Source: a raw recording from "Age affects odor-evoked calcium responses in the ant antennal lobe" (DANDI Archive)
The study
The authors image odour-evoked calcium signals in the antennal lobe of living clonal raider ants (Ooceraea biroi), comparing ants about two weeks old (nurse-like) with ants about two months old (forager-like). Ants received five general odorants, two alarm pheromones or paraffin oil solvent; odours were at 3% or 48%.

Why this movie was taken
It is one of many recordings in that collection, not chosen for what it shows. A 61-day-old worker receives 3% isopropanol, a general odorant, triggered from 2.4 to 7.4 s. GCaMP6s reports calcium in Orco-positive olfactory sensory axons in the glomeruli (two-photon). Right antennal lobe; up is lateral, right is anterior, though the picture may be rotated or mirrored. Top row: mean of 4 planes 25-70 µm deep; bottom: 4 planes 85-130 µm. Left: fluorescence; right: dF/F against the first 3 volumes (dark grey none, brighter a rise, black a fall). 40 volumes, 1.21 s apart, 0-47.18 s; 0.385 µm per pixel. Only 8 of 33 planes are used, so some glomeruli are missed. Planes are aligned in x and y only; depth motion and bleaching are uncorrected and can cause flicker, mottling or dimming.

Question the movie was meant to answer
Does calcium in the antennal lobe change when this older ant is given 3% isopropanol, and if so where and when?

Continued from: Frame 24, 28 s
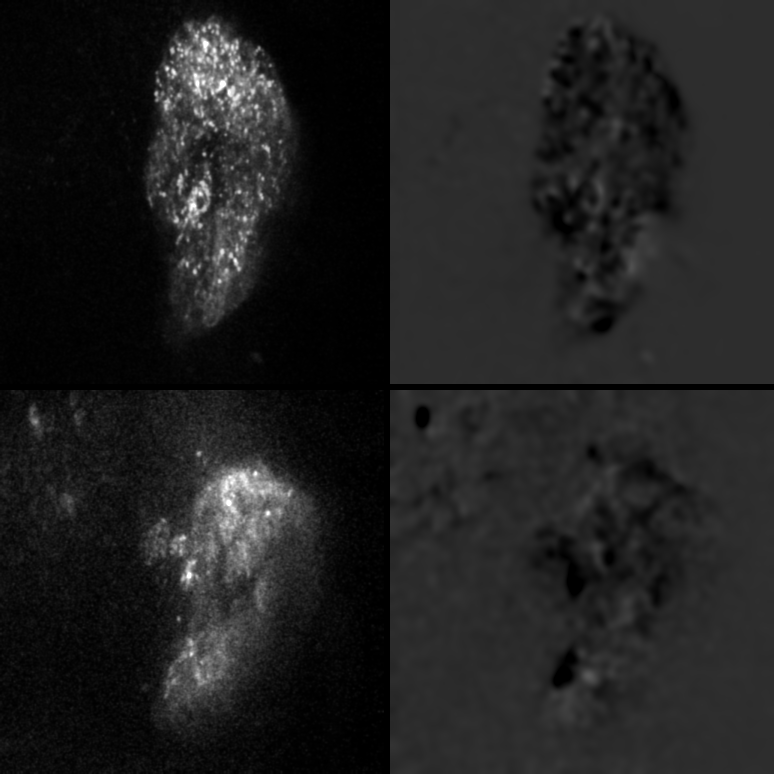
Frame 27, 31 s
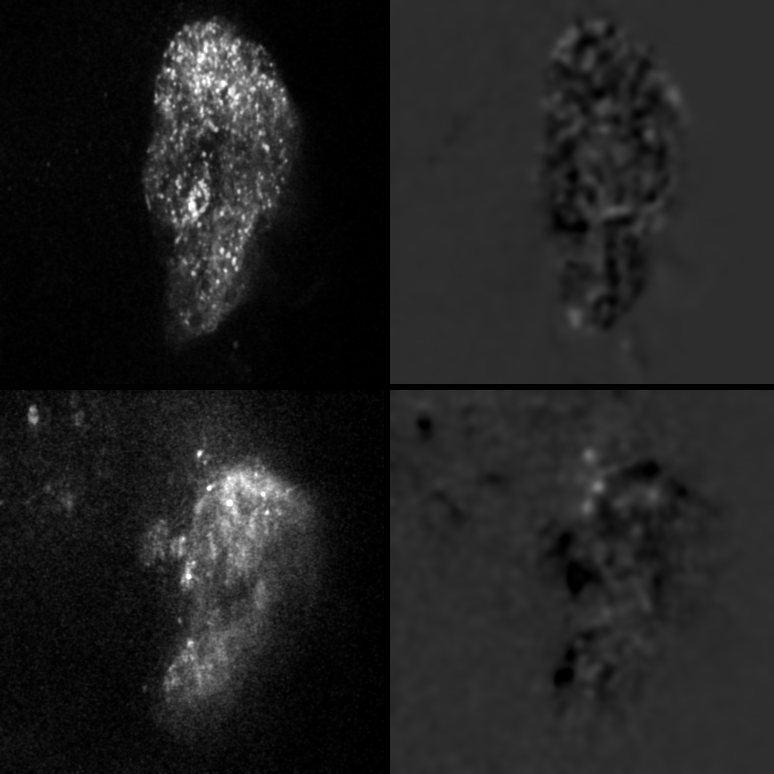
The antennal lobe is settling into a slightly displaced posture, with no sign of a late response almost 24 s after isopropanol ended. In the deep lobe, beads along the posterolateral edge come back into view from 29 s and sharpen by 31 s, together with a punctum just outside that edge. Similar beads were bright before the jolt, and the fall beside the medial mass also predates it, so the tissue may be recoiling towards that earlier offset rather than its original baseline position.

In the shallow lobe, the strong fall at the medial tip weakens while a small rise appears on its posterior side and persists for three volumes. Such persistence could suggest calcium, but its place at the lobe margin beside a fall makes a slight posterior shift of the axons likelier. A thin rise paired with a fall also crosses the lobe beside the ring-like outline, marking a shifted boundary rather than a filled glomerulus.

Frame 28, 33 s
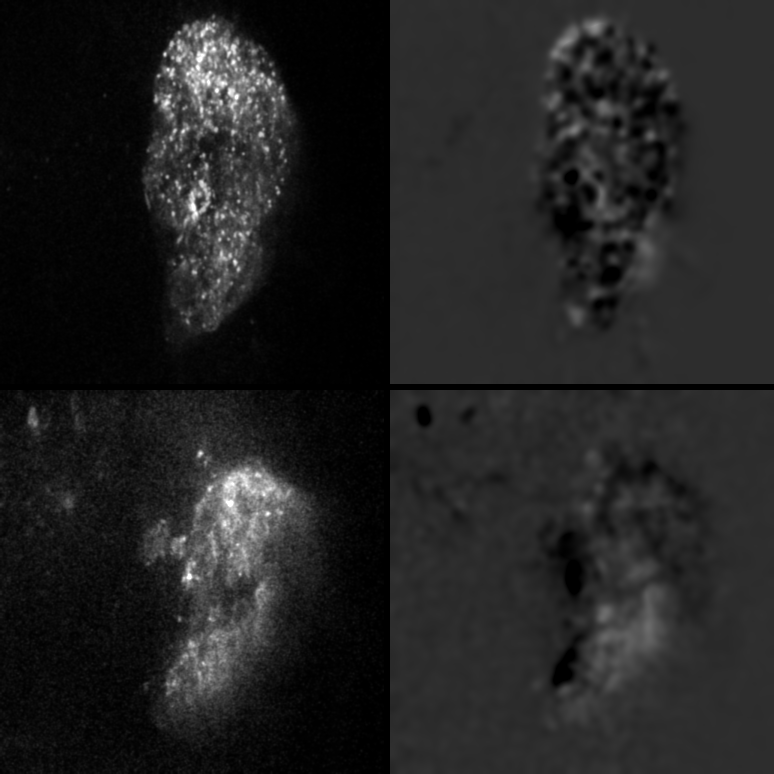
The antennal lobe is not settling as I suggested at 31 s: it moves again about 25 s after isopropanol ended. In the deep lobe, a broad rise spreads through the medial mass and along its anterior side, while falls persist on the posterior edge and at the posterior clusters. The posterolateral beads lose most of their rise, and the fall at the structure outside the lobe deepens, joined by a smaller one beside it. This resembles the band at 18 s, so the tissue has probably returned to a similar displaced posture, bringing denser axons into the medial planes.

The shallow lobe changes at the same time and also returns towards its 17-22 s pattern: a thin crescent of rise marks the anterior side of the ring-like outline, rises and falls intensify, and a diffuse rise appears along the anteromedial margin. Spontaneous calcium in the deep axons remains possible, but would not shift shallow boundaries or dim structures outside the lobe. The small rise at the medial tip persists, still beside a fall, so a boundary shift remains likelier than an active glomerulus.

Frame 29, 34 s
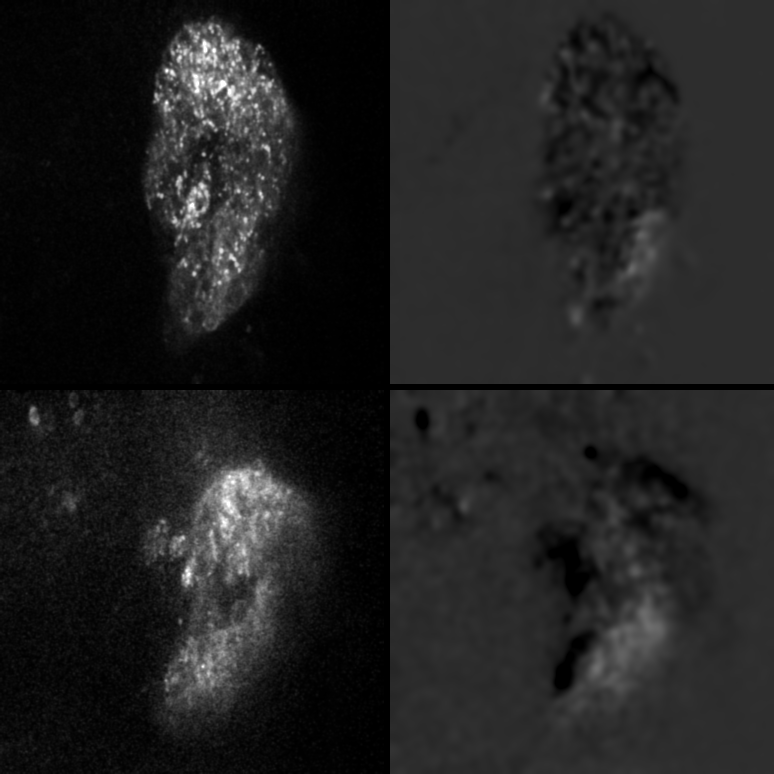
The antennal lobe keeps moving in depth almost 27 s after isopropanol ended, and its shallow and deep parts respond differently. In the shallow lobe, the ring-like outline regains its baseline texture and most of the coarse rises and falls subside, but the diffuse anteromedial rise becomes a defined strip along the margin. The deep medial mass brightens slightly further at about the same place, so a thick band of axons there may have been carried into planes at both depths.

The deep lobe meanwhile loses signal elsewhere: the falls on the posterior clusters and along the medial mass enlarge, a new one opens at the anterolateral margin, and the punctum outside the posterolateral edge disappears. Near the structure outside the lobe, small ring-like profiles appear.

Sustained calcium in the medial axons cannot be excluded, but it would not exchange structures outside the lobe. The small medial-tip rise persists in place, still too close to the margin to call a glomerular response.

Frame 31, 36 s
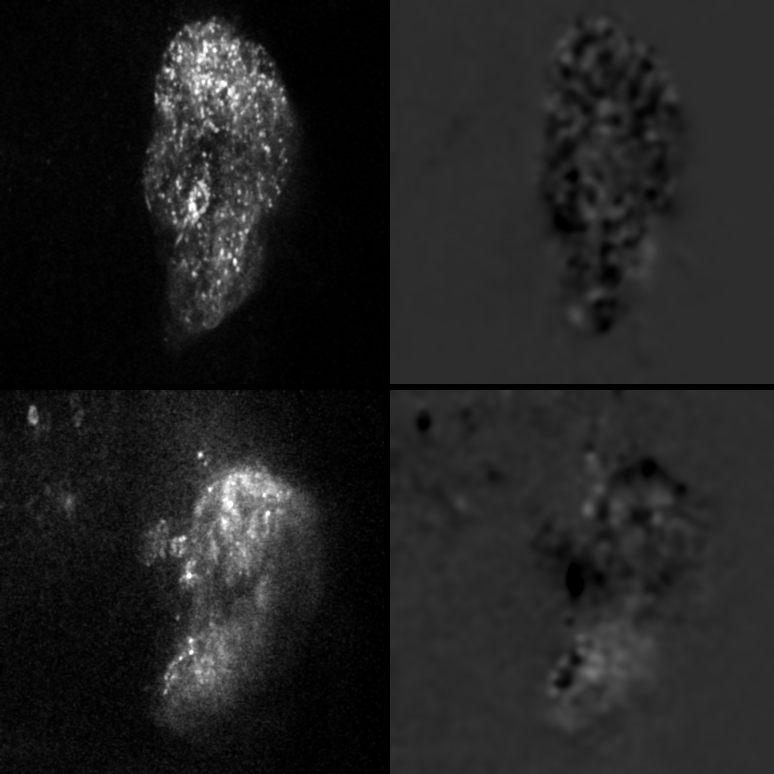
The antennal lobe is drifting back towards the offset posture it held at 31 s, almost 29 s after isopropanol ended, but its parts do not return together. In the deep lobe, the falls at the anterolateral margin and posterior clusters contract over two volumes. The medial-mass rise instead slides medially and posteriorly and brightens at 35 s before it starts to dim, and it is still broad now. Calcium clearance would not move the rise or refill those dark areas.

The punctum outside the posterolateral edge returns, faintly at 35 s and clearly now, and beads brighten again beside it. A row of puncta also comes into focus along the posterior edge of the medial mass, breaking up the fall there. These are probably the edges of axon bundles re-entering the planes.

In the shallow lobe, the anteromedial strip fades while much of the deep rise remains, which weakens the idea that one displaced axon band produced both. Fine mottling strengthens and the fall at the medial tip deepens beside its small persistent rise, so recovery is incomplete and no glomerulus stands out as active.

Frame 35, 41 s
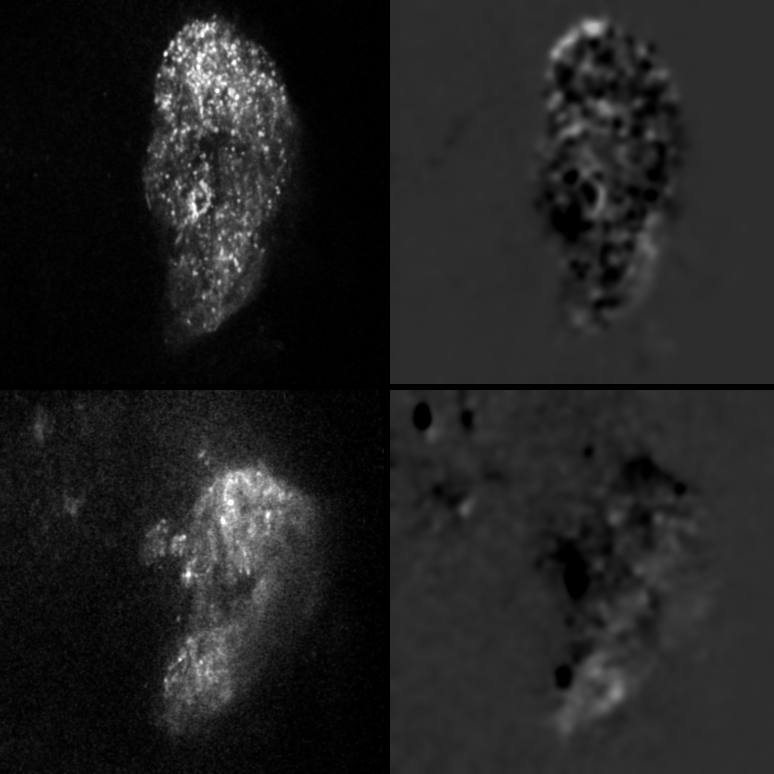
The deep antennal lobe makes another abrupt movement at 41 s, almost 34 s after isopropanol ended, and there the direction seems to reverse, while the shallow lobe largely keeps its posture. The deep medial-mass rise nearly vanishes at 38 s, then rebuilds by 40 s as the beads and punctum at the posterolateral edge brighten and the structure outside the lobe shows its lateral-rise, medial-fall pair. At 41 s those beads disappear, the punctum falls below baseline, and the outside structure dims, leaving a fall with a faint rise medial to it.

The deep rise now extends along the anterior side, while falls at the posterior clusters enlarge. In the shallow lobe, rises at the lateral tip and anteromedial margin strengthen, but they were already present at 40 s and match the 33 s pattern, not the 24-25 s jolt. Deep tissue therefore shifts ahead of shallow tissue, as expected if the lobe is tilting or deforming. A pull from muscle or gut could do this, but its source is not in view.

Local activity could be hidden here, but no glomerulus shows a separable calcium rise.

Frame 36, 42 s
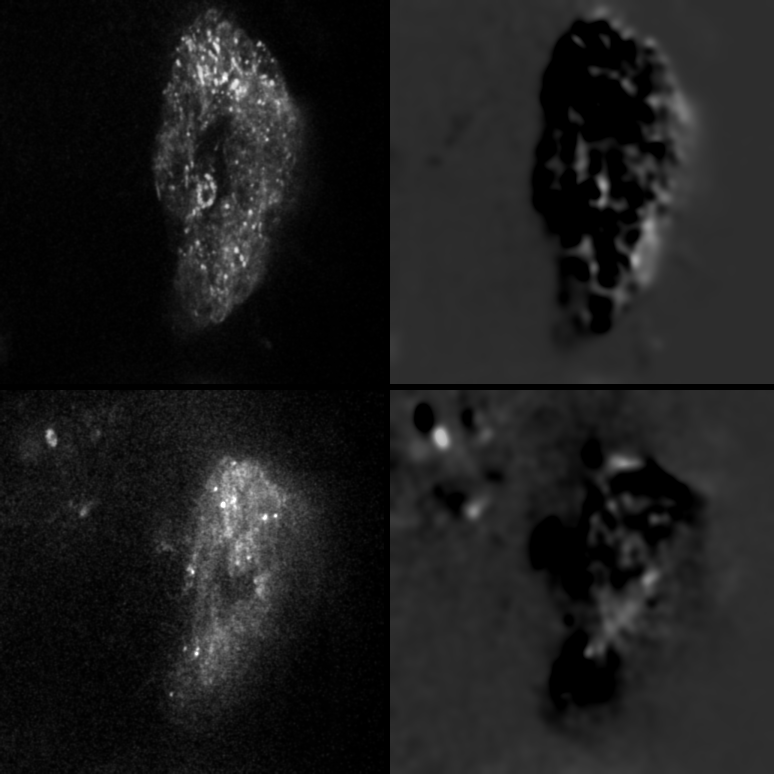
The whole antennal lobe moves much further at 42 s, almost 35 s after isopropanol ended, so the deep shift at 41 s was probably its onset. In the shallow lobe, axons shift anteriorly and laterally, by about 2.4 µm each way. Falls now cover most of the field, rises line the anterior margin, and the central gap widens. The ring-like outline survives but is smaller and displaced the same way, so this glomerulus is probably cut at another depth.

In the deep lobe, the posterior clusters nearly vanish and scattered bright puncta replace the denser axon texture. The structure outside the lobe sharpens and now lies anterior and medial of its resting place; its medial shift opposes the shallow lobe's lateral one, again suggesting tilt or deformation. The driving force is not visible.

The medial-mass rise has flipped to a deep fall within one volume, too abruptly for calcium clearance alone. The rise left between the two deep masses probably marks newly imaged axons.

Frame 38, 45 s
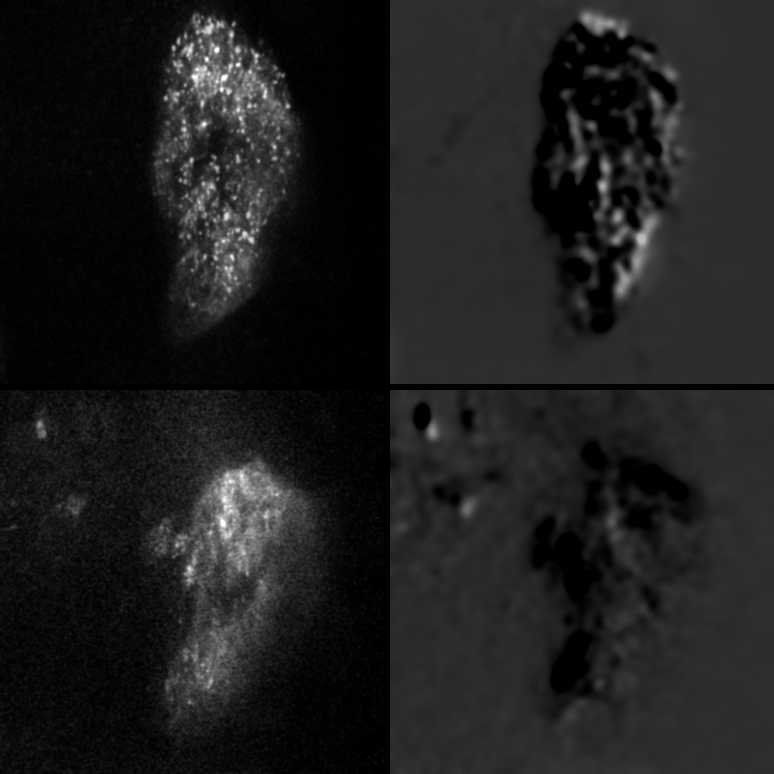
The antennal lobe holds its displaced posture until 44 s, then begins to recoil by 45 s, about 37 s after isopropanol ended. The shallow lobe barely changes over the first volume, its small ring-like outline staying in place, so the pull was probably sustained rather than a brief twitch. The deep lobe is already recovering by then: the posterior clusters start to reappear and are clearer at 45 s, while the falls over them and the medial mass shrink and the rise between the two deep masses nearly vanishes.

At 45 s the shallow ring gives way to dense puncta, with rises along the lateral tip and a narrower anteromedial strip. The structure outside the lobe dims as it moves back posteriorly and laterally. The beaded process seen during the first jolt was back in view at 44 s, beside the second rounded profile, and is now fading. This resembles the 25 s posture, so the tissue is probably returning along a similar path after a larger excursion. The scattered shallow rises probably mark newly imaged axons; no glomerulus shows a separable calcium response.

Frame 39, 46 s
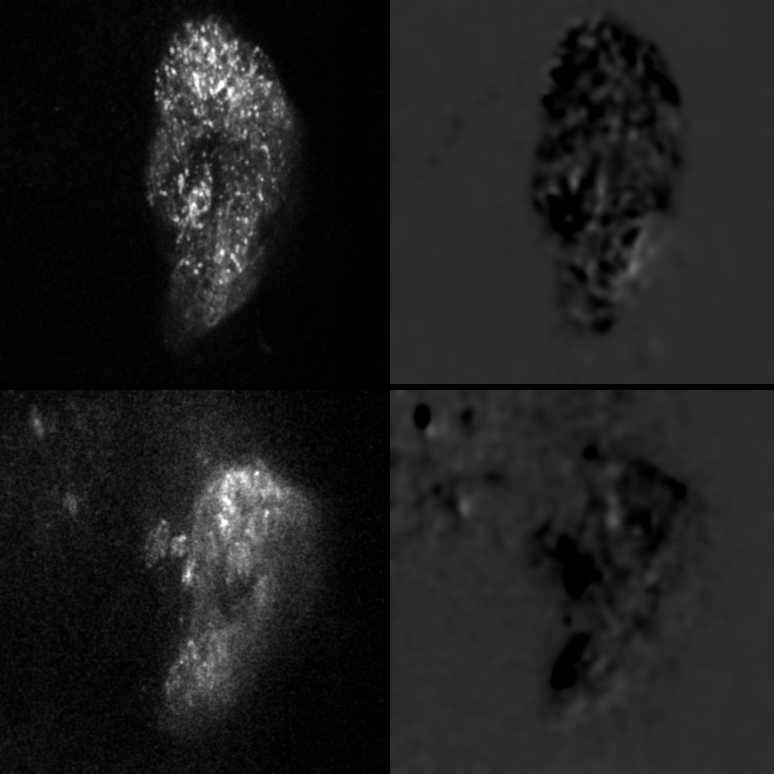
The antennal lobe recoils quickly at 46 s, almost 39 s after isopropanol ended, with its shallow and deep parts now returning together. In the shallow lobe, axons slide back posteriorly and slightly medially. The rise at the lateral tip disappears, the anteromedial strip fades and most falls shrink, while the ring-like glomerular outline returns within the puncta. This repeats the sequence at 27-28 s, so the tissue probably recovers elastically even after the larger excursion.

Recovery is incomplete. A fall still overlaps the posterior side of the ring, so its terminals have probably not regained their baseline depth or position. In the deep lobe, the posterior clusters are well defined again and the anterolateral fall contracts, but the fall along the medial mass's posterior side barely changes. That fall preceded this jolt, suggesting a lasting offset, perhaps with some bleaching. The structure outside the lobe moves slightly farther back posteriorly and laterally. No glomerulus stays bright as the anatomy returns, so there is still no evidence of a late calcium response.

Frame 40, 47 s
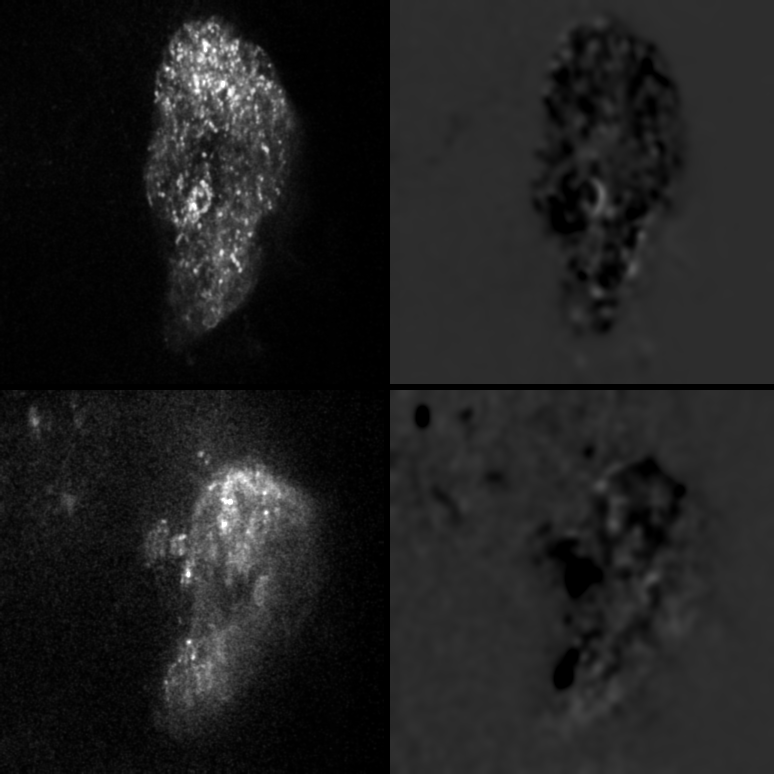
The antennal lobe ends the recording close to its resting anatomy but still slightly displaced, almost 40 s after isopropanol ended. In the shallow lobe, the ring-like glomerular outline is sharp again, with a thin crescent of rise on its anterior side and falls inside and posterior to it. A glomerulus whose terminals were filling with calcium should brighten across its area, so the crescent probably marks a rim sitting slightly anterior of baseline. The anteromedial strip shrinks to a beaded line. Shallow fluorescence is still about 14% below its starting level.

In the deep lobe, puncta reappear outside the posterolateral edge but remain dimmer than at the start, and the small rise beside a structure outside the lobe vanishes. This is closer to the partly recovered posture at 28 s than to the offset one at 31 s. The falls at the posterior clusters and medial mass persist, suggesting lasting displacement, perhaps with bleaching.

Overall, the sensory axons show no response to 3% isopropanol that can be separated from movement. The deep anterior spot at 8 s rose and faded at the right time, but it recurred without odour. A weak response there, or one in unsampled glomeruli, remains possible.

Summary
Odorants open Orco-containing receptor channels in antennal sensory neurons. The resulting spikes bring calcium into axon terminals in antennal lobe glomeruli, where GCaMP6s reports this input. At rest (0 s), dense terminals filled the shallow lobe around a ring-like glomerulus, while deep axons formed lateral and medial masses with posterior clusters. During isopropanol (2.4-7.4 s), paired rises and falls pointed to tissue shifts. A compact anterior spot in the deep lateral mass climbed from about 9% at 4 s to 40% at 8 s and fell to about 7% by 12 s, but returned to about 30% at 13 and 17 s; a separate streak overlapped it at 11 s. From 11 to 21 s the medial axons brightened and dimmed irregularly, probably by moving through the imaged planes. The lobe jolted at 24 s and had largely recoiled by 28 s, then drifted between displaced postures from 31 to 40 s. The deep lobe began a larger excursion at 41 s; the whole lobe was displaced at 42-44 s and had largely recoiled by 46-47 s. The cause of these movements is not visible.

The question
The movie answers the question only partly: no calcium response to 3% isopropanol can be separated from movement, but there is a credible candidate. The deep anterior spot rose through the odour, peaked about 1 s after it ended and faded within 4 s. It lies within about 2 µm of a glomerulus that 3-hexanone clearly activates in another recording of this ant. Against it, the spot returned to about three quarters of its peak at 13 and 17 s without odour, displacement may account for about half of its 8 s rise, and it did not brighten in this ant's other isopropanol recording, which was imaged at a different depth. A weaker shallow rise on the posterior side, about 18% at 8 s, lies near a patch that brightened in that second isopropanol recording, but here it lasted past 20 s and came back with displaced postures. Shallow rises at 4 s were partly present before the odour. The strongest changes, at 24-27 s and 41-45 s, rearranged the anatomy well after the odour ended, so they are movement. Responses in unsampled glomeruli remain possible, and without a solvent comparison this trial cannot settle it.

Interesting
1. The lobe made two large excursions about 18 s apart and recoiled each time, with shallow and deep tissue shifting differently. Muscles attached near the brain, gut movement or haemolymph pumping could deform it. I am confident of the movement but not its cause. Filming the antennae, mouthparts and abdomen during imaging, with solvent trials, would test cause and any link to odour.

2. The shallow ring-like glomerulus has a bright rim, so its sensory terminals may be concentrated in an outer shell. In honeybees, axons from one class of olfactory sensilla branch mainly in the outer regions of glomeruli [PMC4148592]. I am moderately sure, since a single section could mislead. Full-depth imaging with a synaptic co-label would test this.

3. Bright structures lie outside the deep lobe. A thin, beaded process runs beside a faint rounded profile there; it is faint from about 16 s, stands out at 24-25 s and again at 44 s, and appears in this ant's other isopropanol recording, so it is lasting anatomy that movement brings into view. These could be stray sensory axons, other neurons or glia expressing the reporter, tracheae or autofluorescent cells. I am unsure which. Imaging ants without GCaMP, plus anti-GFP staining with neuronal and glial markers, would distinguish these.

